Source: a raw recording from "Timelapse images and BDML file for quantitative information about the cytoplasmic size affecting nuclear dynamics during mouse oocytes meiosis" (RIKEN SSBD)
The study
The authors filmed live mouse oocytes with normal, experimentally halved or doubled cytoplasm through meiosis I by 3D confocal time-lapse, to test how cytoplasm size affects the acentrosomal spindle and chromosome alignment.

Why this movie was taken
It is one of several recordings of doubled-cytoplasm oocytes, collected for comparison with other cytoplasm sizes. Magenta: chromosomes (H2B-mCherry). Green: microtubule-organising centres (mNeonGreen-Cep192). These label names are inferred from companion recordings. It is a single panel, about 53 µm wide, around the chromosomes and smaller than the cell; 0.133 µm per pixel. There are 89 frames; the interval is not recorded (3 or 5 min in other recordings, so about 264 or 440 min in all, inferred). The time of nuclear envelope breakdown is not recorded. Each frame is a maximum projection of 28 planes 1 µm apart, lightly smoothed, at fixed contrast, so depth is lost. The spindle is unlabelled and may lie side-on, tilted or end-on. The stacks were apparently top-hat filtered and registered, so cytoplasm and overall drift are not shown. Sudden dimming may be loss of focus.

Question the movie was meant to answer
In an oocyte with doubled cytoplasm, how do the microtubule-organising centres and chromosomes change in arrangement and position over meiosis I?

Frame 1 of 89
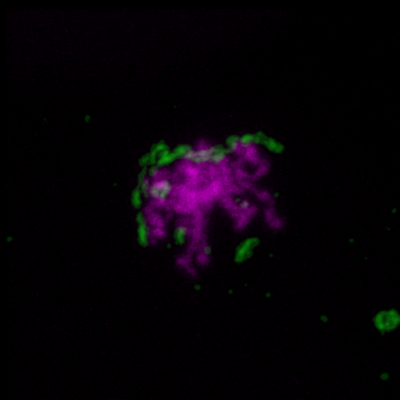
A mouse oocyte has no centrioles, so it builds its meiosis I spindle from many acentriolar microtubule-organising centres (MTOCs), marked here by Cep192, which recruits microtubule nucleators. In normal oocytes, kinases and motors stretch and fragment these MTOCs around nuclear envelope breakdown. Microtubules then grow around the chromosomes, kinesin-5 helps push the MTOCs apart into two poles, and paired homologues (bivalents, marked by H2B) align between them before separating. Doubling the cytoplasm probably adds MTOC material and dilutes factors from the single nucleus, so the recording probes whether poles and alignment still form properly.

The oocyte appears to be close to nuclear envelope breakdown, just before or after. Its chromatin is still a diffuse, tangled mass about 20 µm across, with arms reaching outward and no distinct bivalents. Cep192 forms elongated, beaded ribbons along two sides of that mass, with shorter pieces elsewhere, as expected of MTOCs being stretched over the nuclear surface; the envelope itself is unlabelled. Patches overlying the chromatin may lie above or below it in this projection. A compact, ring-like MTOC almost 30 µm away and scattered small foci remain in the cytoplasm, not yet part of the assembly. No two-pole arrangement exists yet.

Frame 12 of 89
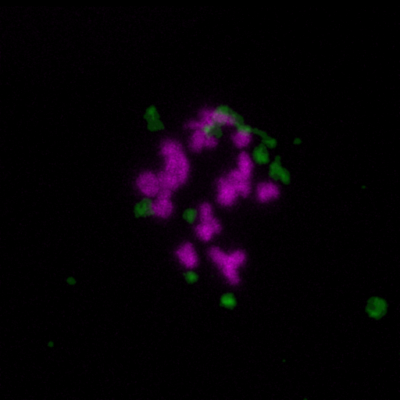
The oocyte has most likely passed nuclear envelope breakdown and entered early prometaphase. The Cep192 ribbon first drew out into a smooth arc over the chromatin, suggesting that the envelope was still intact at the start. In normal oocytes, dynein stretches MTOCs this way along the envelope. The arc then broke into pieces, some still strung together. In most normal oocytes stretching alone begins to fragment MTOCs before breakdown, and kinesin-5 continues afterwards [PMC4501430], so the break does not time breakdown by itself; the condensing chromosomes are better evidence.

The chromatin condensed into compact bodies, too few for 20 bivalents, so several must overlap or cluster. They now spread around a mostly chromosome-free centre. In normal oocytes, growing microtubules push bivalents outward onto an early spindle ball, and probably do so here. Most MTOCs lie outside the chromosomes, with more on one flank, but no two poles have formed. The large cytoplasmic MTOC remains about 27 µm away. Both labels dimmed mid-interval, even on that distant MTOC; chromatin has recovered and Cep192 to about two thirds, so focus or imaging is likelier than protein loss, though some gaps in the ribbon may be exaggerated.

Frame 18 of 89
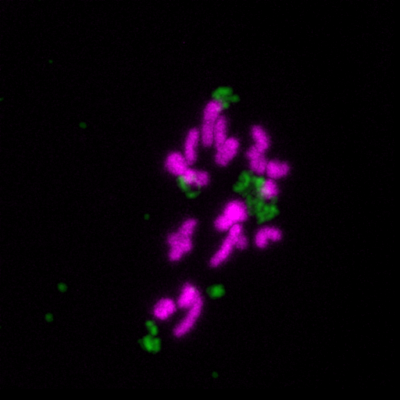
The oocyte is in prometaphase, resolving its bivalents and sorting its MTOCs, but two clear poles have not yet emerged. The chromatin clumps sharpened into distinct rods and bent bodies, consistent with condensin-driven compaction, though some still overlap. Many lie roughly along the long axis of the array, which stretched from about 24 to 31 µm. MTOC clusters now cap both ends, about 35 µm apart, so microtubules sorted by kinesin-5 are probably elongating the unlabelled spindle ball; a change in its tilt could contribute.

The remaining Cep192 ribbon did not keep fragmenting: it shortened and gathered into a lacy cluster, probably through minus-end motors such as dynein or kinesin-14. That cluster, now the largest, lies midway along one flank, and other MTOCs remain among the chromosomes, so sorting is incomplete. Bivalents are spread along the array, not aligned at an equator. The large cytoplasmic MTOC came nearer and then vanished abruptly, without visible fusion, so it probably left the imaged volume.

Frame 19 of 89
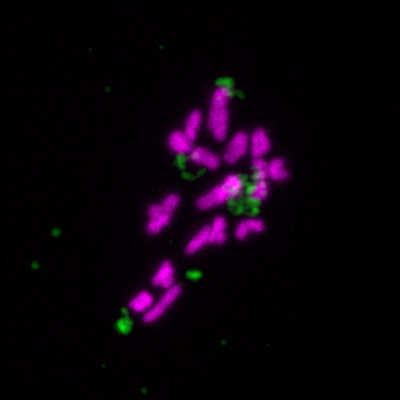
The oocyte's early spindle is being turned and rearranged without lengthening further. The MTOC clusters capping the two ends stay about 35 µm apart, but the axis between them tilts by several degrees. The bivalents near one end swing sideways by about 3 µm with their capping MTOC and a nearby flanking one. This shared movement suggests that the unlabelled microtubules already link chromosomes and MTOCs mechanically, though whole-spindle rotation or a change in tilt would look similar.

At that end, the cap's two lobes draw into a rounder, brighter focus, consistent with minus-end motors clustering MTOC material. The largest cluster also looks more compact but remains among the bivalents midway along the array, while the smaller one on the opposite flank opens into a thin, broken arc. MTOCs are therefore compacting locally before they are sorted to poles. Several bivalents have reoriented and some overlapping ones now separate more clearly, but they still occupy the whole array with no equator.

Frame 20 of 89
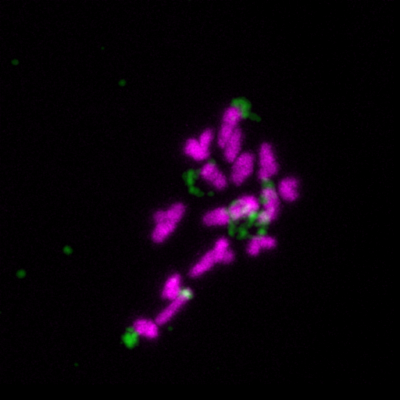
The oocyte's spindle is no longer visibly elongating. The Cep192 caps remain about 34–35 µm apart, and most chromosomes and MTOCs shift together, as expected for whole-array drift. The local changes are at the end with the compact cap. There, three chromosome bodies that lay partly side by side fall nearly into single file as one moves about 2 µm to meet the cap and the thin rod slips back from it. A bright flanking MTOC also moves roughly 2–3 µm inward and now overlaps the rod's far end. Narrowing of this end by microtubule bundling and minus-end motors could explain both, though rotation about the long axis would look similar.

The largest cluster has loosened into an open lacework over neighbouring bivalents, so the compaction noted earlier was not sustained. Its material is probably still being pulled in competing directions rather than sorted to a pole. The bivalents remain strung along the whole array, and their contact with MTOCs in projection does not establish kinetochore attachment.

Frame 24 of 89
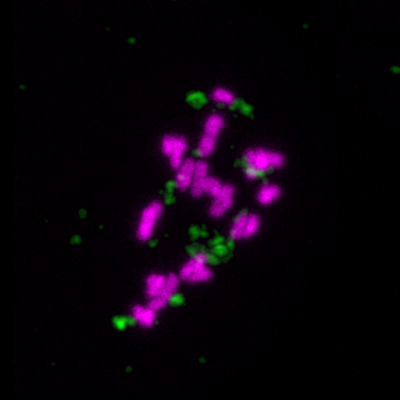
The oocyte is now splitting its largest MTOC cluster and sorting the parts in opposite directions, though still incompletely. A strand of Cep192 on the cluster's upper side detaches as a separate piece and shifts steadily toward the upper end with a small bivalent, joining the original cap, which swings sideways. That end becomes a broad front of two MTOCs about 6 µm apart with the bivalent between them, so it is not one focused pole.

The rest of the cluster instead shifts about 5 µm toward the lower end, and a second piece apparently stays behind among the flanking bivalents. Fragmentation by kinesin-5 after nuclear envelope breakdown lets normal oocytes share MTOC material between two poles [PMC4501430], and sliding of antiparallel microtubules, with dynein pulling MTOCs poleward, could separate it this way; rotation in depth could contribute, but the unequal movements do not fit simple drift. The main cluster remains lacy, still in conflict rather than captured by a pole.

The end caps are now about 31–33 µm apart, so there is no further elongation. Bivalents have moved away from around the cluster and crowd near the lower cap, undoing the single file noted earlier, and no equator has formed.

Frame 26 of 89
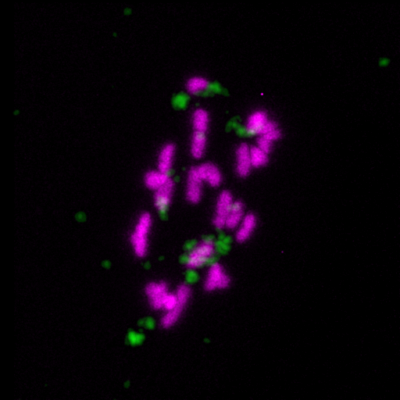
The spindle is still sorting MTOCs, and its bivalents are lining up lengthwise. A Cep192-marked MTOC on one flank moves about 3 µm closer to the upper end along with its chromosome group, which opens into separate bodies, extending the opposed sorting seen before. The compact MTOC near the lower cap instead moves away from that cap toward the large cluster, so lower-end material is not simply converging on a pole. Clustering by minus-end motors at this off-pole site probably competes with poleward transport.

Many overlapping bivalents resolve into rods roughly parallel to the long axis. Tension from microtubules toward both ends could orient them so, though attachments are not visible. One bivalent slides into the large cluster, which now surrounds it in projection. Others withdraw from the lower cap, leaving a gap, perhaps through chromosome-arm ejection forces. The array turns about 10° with little lengthening, and no equator has formed.

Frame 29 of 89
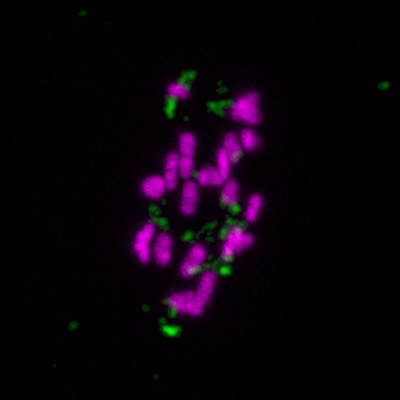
Sorting at the off-pole site has turned into break-up: the large Cep192 cluster is being pulled open into strands, while chromosomes slide past the MTOCs. The lacework that surrounded a bivalent now spreads about 9 µm across the array as a compact piece, a thin beaded thread and patches at both ends of the overlapping bivalents. Opposing pulls by kinesin-5 and minus-end motors probably stretch it, so the earlier local clustering has not held.

On the opposite flank, one bivalent slips about 7 µm lengthwise past a nearly stationary MTOC to lie beside its neighbour, probably by transport along microtubules.

The MTOC sorting toward the upper end is now level with the cap but still about 6 µm to its side, so that pole remains broad. A central rod retreats from the upper cap, yet bivalents remain at both ends, without an equator. The lower cap swings about 5 µm sideways together with nearby MTOC and chromosomes, turning the array by roughly 12°, without lengthening it.

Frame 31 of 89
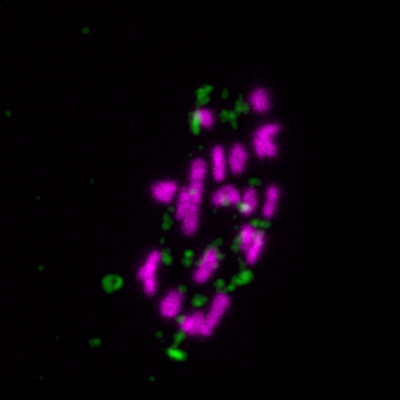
The oocyte's spindle keeps splitting its off-pole MTOC material without delivering it to two poles. The left-flank Cep192 pair separates steadily, from about 2 to 5 µm along the array, as kinesin-5 sliding could produce. The large cluster's strands break into discrete foci. One lags toward the lower end as the bivalent it overlapped withdraws, while the brightest enlarges, probably by gathering strands, and moves away from the lower cap.

Chromosomes slide independently too: a left-flank bivalent passes its neighbour to move roughly 4–5 µm nearer the lower cap, while several on the opposite flank shift upward relative to both caps. These opposed movements suggest transport along microtubules, not simple drift. Overlapping bodies also resolve, but no equator forms and the caps remain about 34–35 µm apart.

A ring-shaped cytoplasmic MTOC appears, first blurred and then sharp as if rising into the imaged volume, and comes to within about 5 µm of the left bivalents. It matches the earlier one in size, about 3 µm across, but it is on the opposite flank of the array, so it may be that MTOC after passing above or below the spindle, or a different one. It has not joined the spindle.

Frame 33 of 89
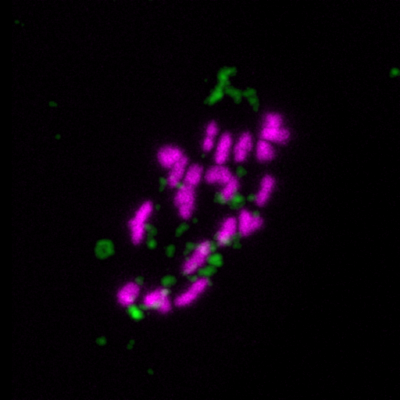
The spindle is consolidating its upper pole while its lower end stays crowded. The two Cep192 pieces at the upper cap join, at least in projection, into one branched structure. It is still about 7 µm wide, so it is clustered but not focused, as expected of minus-end motors gathering MTOCs. The small bivalent that overlapped this cap pulls away, and its neighbours form a row of rods side by side below a chromosome-free gap. Congression forces such as arm ejection probably move them, but this row is too near one end to be an equator.

The lower cap instead moves up against the chromosomes, bringing the caps to about 32 µm apart. Its bivalents separate into a loose row, while the large off-pole cluster splits into two foci still wedged between bivalents. The left-flank MTOC pair widens further, to about 7 µm, supporting continued sorting. Much of the remaining movement fits a roughly 15° turn of the whole array. The ring-shaped MTOC shifts in the same direction as the nearby bivalents but remains outside.

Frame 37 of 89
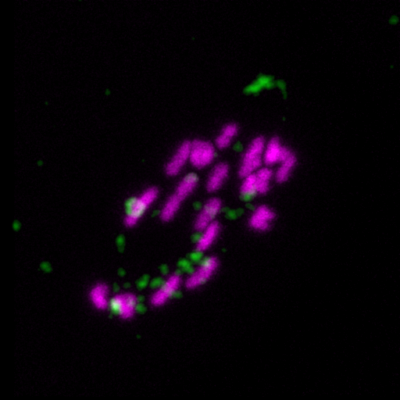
The spindle is consolidating its upper pole and apparently taking in a cytoplasmic MTOC, while its lower half stays disorganised. The ring-shaped MTOC travels about 7 µm, meets the left-flank bivalent and stays on it while sliding along its side. Dynein-driven capture on spindle microtubules would explain this, although the MTOC could lie above or below the chromosome.

The upper Cep192 cap compacts from branches into a wedge about 6 µm wide, consistent with minus-end clustering, and its chromosome-free gap widens. The off-pole cluster instead gathers briefly, stretches beside the lower-right bivalents and breaks into foci. With neighbouring foci, these form a chain leading to the lower cap; the main pieces stay about 12 µm from that cap, so poleward sorting remains incomplete.

The caps separate to about 35 µm as their axis turns roughly 12°. Most rods now lie nearly parallel to it, probably under bipolar tension, yet bivalents still surround the lower cap and no equator has formed.

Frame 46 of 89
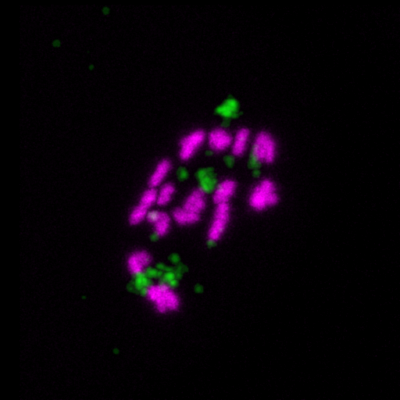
The oocyte's spindle is finally gathering its lower MTOCs into a pole while taking a stray MTOC into its middle. The Cep192 chain contracts onto the lower cap, forming a lumpy cluster about 8 µm wide. The upper cap rounds into a focus about 3–4 µm across, so minus-end clustering now seems to be prevailing at both ends. The caps stay about 33–35 µm apart at first, then close to about 25 µm as the chain collapses. This could be real shortening, though tilting in depth would foreshorten the spindle too.

The ring-shaped MTOC first separates from its bivalent, so the contact noted earlier was not stable. It then moves among the chromosomes and becomes lobed, probably remodelled by spindle motors, but remains off-pole.

Two lower-flank bivalents join the main group while another joins those at the lower pole, opening a gap. A small bivalent moves toward the upper cap, then returns. The chromosomes left around and beyond the lower cluster show that congression is incomplete, with no equator.

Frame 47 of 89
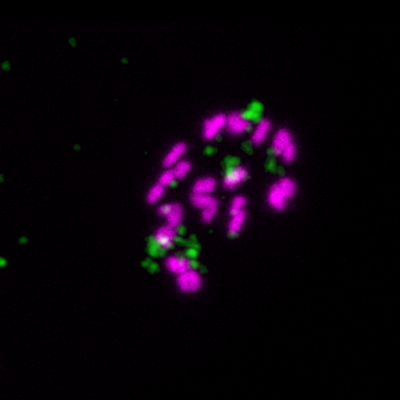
The spindle is not holding the compact lower pole it had just gathered: its Cep192 cluster opens into two lobes and a small detached piece, with chromosomes between and below. Pole-focusing by minus-end motors therefore still seems too weak against outward sliding, or against the chromosomes crowded there, so my earlier view that clustering was prevailing at both ends was premature for this end. The chromatin at this pole resolves into two bodies, while the bivalent on its inner side closes most of the gap to the main group.

The upper cap stays compact but meets the row of rods, losing its chromosome-free gap, and the caps close to about 21 µm apart. Both ends drawing inward could mean real shortening, but tilt in depth would also make a cap overlap the chromosomes.

Midway along, one bivalent separates from its neighbour and now overlaps the former ring-shaped MTOC, which otherwise largely moves with the array. Attachment cannot be inferred, and no equator exists.

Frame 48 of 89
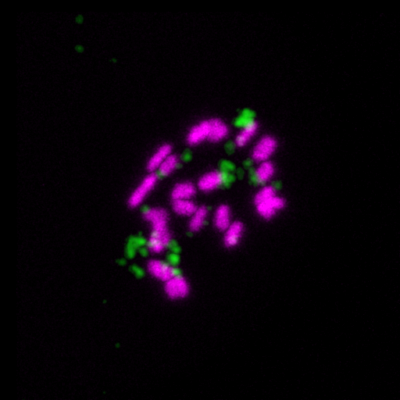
The spindle is reshuffling individual bivalents against its MTOCs without gaining a sharper pole. After discounting a shared drift of roughly 2 µm, the bivalent midway along the array slides off the former ring-shaped MTOC, offset by nearly 3 µm more and touching it mainly at one end. Their overlap was therefore not a fixed relationship. The MTOC stays lobed and off-pole, probably still pulled by competing sliding and minus-end forces.

Several clumps now resolve into distinct bodies in the middle and on the right flank, giving nearly the 20 bivalents expected. Local rotation or sliding probably separates neighbours; homologue separation is unlikely because nothing divides in concert.

The upper cap leaves its former bivalent neighbour and now overlaps the thin rod. The lower Cep192 lobes remain split about 5 µm apart around chromatin. With the caps still about 21–22 µm apart, inward movement has paused. No equator is evident, though a tilted view could hide one.

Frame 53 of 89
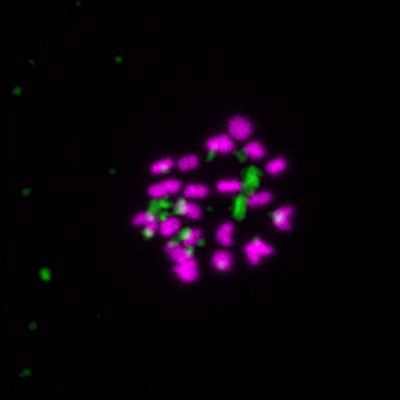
The spindle is probably tilting toward end-on while it turns. The main Cep192 groups close from about 21 to 12 µm apart and move from the ends of the array to well inside the chromosomes, yet the bivalents still spread over about 21–23 µm. The axis between the groups swings by roughly 35°, and many rods swing with it, so the unlabelled microtubules probably still orient them. Several bivalents also look shorter or rounder, as foreshortening would make them. Real shortening could contribute, but this strengthens tilt as the explanation for the earlier inward movement of the caps.

The former ring-shaped MTOC and the upper cap now touch end to end. Their separation shrank in about the same proportion as the cap distance, so fusion cannot be assumed. The lower cluster remains a scatter of foci between bivalents, so that pole is still unfocused. About 20 separate bodies are now countable, which fits homologues still being paired. An equator cannot be judged in this view.

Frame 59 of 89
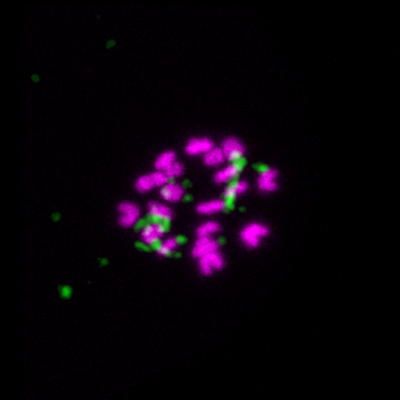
The oocyte's spindle keeps turning in an oblique view while it consolidates MTOCs locally on both sides. The main Cep192 groups close to about 9 µm midway through the interval and then part again to about 12 µm, so the spindle probably passed through its most end-on position. The line between them swings by about 20° one way and then nearly 40° back, and the bivalents roughly follow, so poles and chromosomes still turn largely as a linked structure.

Lower foci that were scattered between bivalents gather into a lacy ring about 6 µm wide around two or three chromosomes, as minus-end motors could do. Those chromosomes seem enclosed by MTOC material, although they could lie above or below it. This site is therefore gathered but not focused.

The former ring-shaped MTOC and the upper cap now form one thinner, continuous bar about 7 µm long. Joining is more plausible than before, but overlap in depth remains possible. One rod slides along the bar to its lower end, so it is not fixed to it. The bivalents loosely ring a chromosome-poor centre, as an oblique view of chromosomes around a spindle might show, and homologues show no concerted separation.

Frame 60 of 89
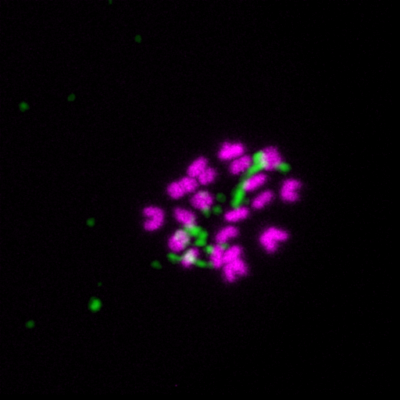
The oocyte's MTOCs are shifting mostly sideways against its chromosomes rather than toward each other. After allowing for a shared drift of about 3–4 µm, which cytoplasmic foci roughly share, the main Cep192 groups come only about 1 µm closer, while the bivalents still span nearly 20 µm. The upper bar moves about 2 µm, largely across the line joining it to the lower cluster, which itself shifts by 1–2 µm. That line swings by roughly 15° while the bar turns by a similar amount the other way. The movements therefore do not show clear further tilting toward end-on; a small roll of a spindle already seen obliquely, with its poles at different depths, or motors moving individual MTOCs could produce them.

The bar moves as one smooth, slightly bent structure, making true joining of its two MTOCs more likely. Rods it had crossed now lie beside it, so at least part of the earlier overlap was not stable attachment. A small MTOC likewise leaves one bivalent and now touches its neighbour.

The lower ring opens into a compact arc and a thin strand, so its enclosure of chromosomes was transient or an effect of projection. About 20 bodies remain, without concerted separation.

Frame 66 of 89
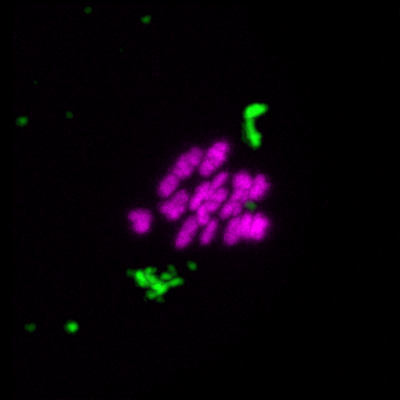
The oocyte has a clearer bipolar spindle, with MTOCs at both ends and bivalents between them. The main Cep192 groups separate from about 12 to 25 µm, slowly at first and then faster, as rods lengthen in projection and align more nearly with the axis. The spindle is therefore probably tilting back toward side-on, though kinesin-5 elongation could contribute; this weakens the earlier alternative of real inward sliding.

The upper bar leaves as one bent piece, supporting joining of its MTOCs, and a small neighbour apparently merges with its outer end. The lower strands gather into a lacy cluster about 7 µm wide, still unfocused. Most foci among the bivalents disappear from between them, probably carried poleward by dynein, but one dim focus remains on the right flank.

Congression has probably progressed: no bivalent now lies beyond either pole, unlike the earlier view at similar cap spacing. Yet they form a belt about 15 µm deep with one outlier, not a tight plate, and show no concerted separation.

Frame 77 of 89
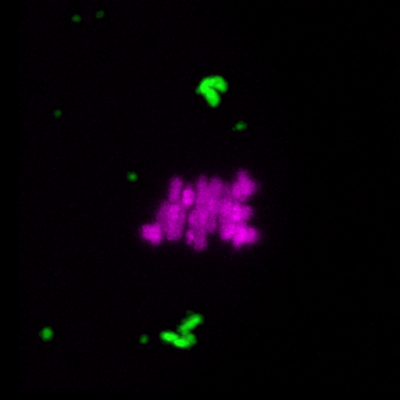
The oocyte now has a coherent bipolar spindle and is completing congression, approaching a metaphase-like arrangement. The main Cep192 groups move from about 25 to 30 µm apart early on, then slowly to 32–33 µm. The early jump may be largely continued tilt toward side-on; the later creep could be kinesin-5 elongation. When the pole axis swings by about 25–30°, the rods swing with it, so poles and chromosomes turn together.

The bivalents draw into a belt about 10–11 µm deep, midway between the poles, and the outlier joins its edge. One right-flank bivalent lags toward the upper pole, carrying an overlapping Cep192 focus. Then they part: the bivalent returns to the belt while the focus moves to about 6 µm from that pole, directly supporting poleward MTOC sorting alongside chromosome congression.

The upper MTOC folds into a compact hook. The lower lacework consolidates into bars that split and rejoin, so it remains the broader pole, within the barrel-like range usual for mouse oocytes [PMC5797964]. Homologues show no concerted separation.

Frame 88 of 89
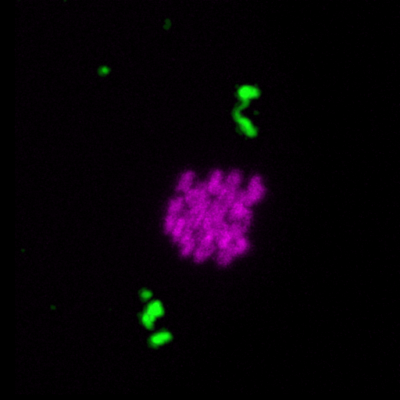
The oocyte keeps its bivalents between two MTOC poles, but those poles are not tightening. The pole axis and rods turn together by roughly 15°, so the spindle still behaves as a linked structure. The early fall in Cep192 spacing, from about 32 to 30 µm, probably reflects tilt. After that the spacing holds, yet the chromosome belt grows rounder over the last several frames, reaching 12–13 µm deep while narrowing crosswise from about 14 to 11 µm. Tilt alone would not readily narrow it, so gradual stretching of bivalents along the spindle is likelier, though loosened alignment could contribute. No central gap or two departing sets appear, so homologue separation is not evident.

The lagging focus near the upper pole apparently joins it, completing the poleward sorting noted earlier. That pole then unfolds into two lobes on a thin bridge, while a bar detaches from the lower cluster, as kinesin-5 sliding could produce. A cytoplasmic MTOC nears the lower pole steadily, from about 18 to 11 µm and then to 6–7 µm; in the final frame a focus of the same size sits against the cluster. Such an inward run suggests dynein-driven capture.

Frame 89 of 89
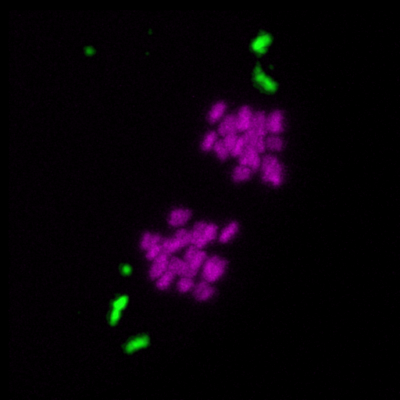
The oocyte has entered anaphase I: its paired homologues have parted into two sets. Their centres are now about 17 µm apart, with a chromosome-free gap of roughly 5–6 µm between them. Separase cleaving arm cohesin after APC/C activation normally triggers this, and nearly synchronous separation fits such a switch. A companion doubled oocyte parts just as abruptly, from a coherent belt within one interval, so the whole separation can fit here; the belt's slower rounding beforehand may have been bivalents stretching under tension.

Each set has moved about 4 µm closer to its Cep192 pole, while the poles have spread from about 30 to 38 µm. Chromosome-to-pole movement and spindle elongation therefore seem to act together, though tilt could alter both distances.

The poles remain broad: the upper bridge breaks and the lower bars spread. The small MTOC that had just arrived from the cytoplasm now lies beside the lower chromosomes, about 5 µm from the nearest bar, so it had not merged with that pole. Broad, barrel-like poles are usual in mouse oocytes [PMC5797964], so their width here need not signal a defect. No chromosome lies stranded midway, but overlap prevents an accurate count, so equal segregation is unproven.

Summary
This oocyte builds its meiosis I spindle without centrioles, from Cep192-marked MTOCs that microtubule motors probably stretch, slide and cluster. Frame intervals are inferred as 3 or 5 min. By frame 12 (33 or 55 min), the Cep192 ribbon had broken up and the chromatin had condensed into bodies around a chromosome-poor centre. By frame 18 (51 or 85 min), MTOCs capped both ends of an elongated array, but the largest cluster lay between them; it then split, with parts moving toward opposite ends. Until about frame 46 (135 or 225 min), off-pole MTOCs repeatedly split and regrouped while bivalents slid independently, with no equator. A probable tilt then obscured the axis, most strongly at frames 53–60. By frame 66 (195 or 325 min), bivalents lay between two MTOC groups, and by frame 77 (228 or 380 min) they formed a belt about 10–11 µm deep. At frame 89 (264 or 440 min), the homologues had parted into two sets, marking anaphase I.

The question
The movie answers this partly. MTOCs go from ribbons over the chromatin (frame 1), through end caps plus off-pole clusters (frames 18–46), to two groups about 32–33 µm apart (frame 77). Bivalents go from a diffuse mass, through a long scattered array (frames 24 and 37), to a central belt (frame 77), then two sets about 17 µm apart (frame 89). The order is clear: end caps appear early, whereas MTOC sorting and congression finish late. Pole distances and alignment at frames 47–66 are uncertain because of tilt. An electrofusion control, inferred to have normal volume, also passes through a scattered array with mid-spindle MTOCs before its belt, and another doubled oocyte has two end groups by its frame 30. Disorder of this kind is therefore not unique to doubled cytoplasm, and late sorting is not constant among doubled oocytes. Without breakdown times, a known interval and more cells, this movie cannot show that doubling causes delay or disorder.

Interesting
1. The poles stay broad and in several pieces as homologues separate (frames 88–89). Broad, barrel-like poles are normal in mouse oocytes [PMC5797964], and the control also ends with bars or rings roughly 6–9 µm across, so this is not itself a defect. Whether doubling leaves the pieces less well joined is unknown. Microtubule imaging and 3D MTOC counts, compared across cytoplasm sizes, would test this.

2. A ring-shaped cytoplasmic MTOC apparently joins the spindle late, touching a bivalent, leaving it, and later forming a bar with the upper cap (frames 31–66). Extra peripheral MTOCs could thus unsettle pole assembly. Joining is likely, but whether it is the ring lost after frame 13 is open, because it appeared on the opposite flank. A smaller MTOC also arrives at the lower pole just before anaphase (frames 77–88). Photoconverting such MTOCs, then ablating them or inhibiting dynein, would test their fate and effect.

3. A Cep192 focus and a bivalent lag together near the upper pole, then part in opposite directions (frames 66–77). Off-pole MTOCs might perturb kinetochore attachment or merely share a microtubule bundle. The parting is fairly certain, the linkage is not. Kinetochore and microtubule imaging in 3D, with ablation of the focus, could distinguish these.

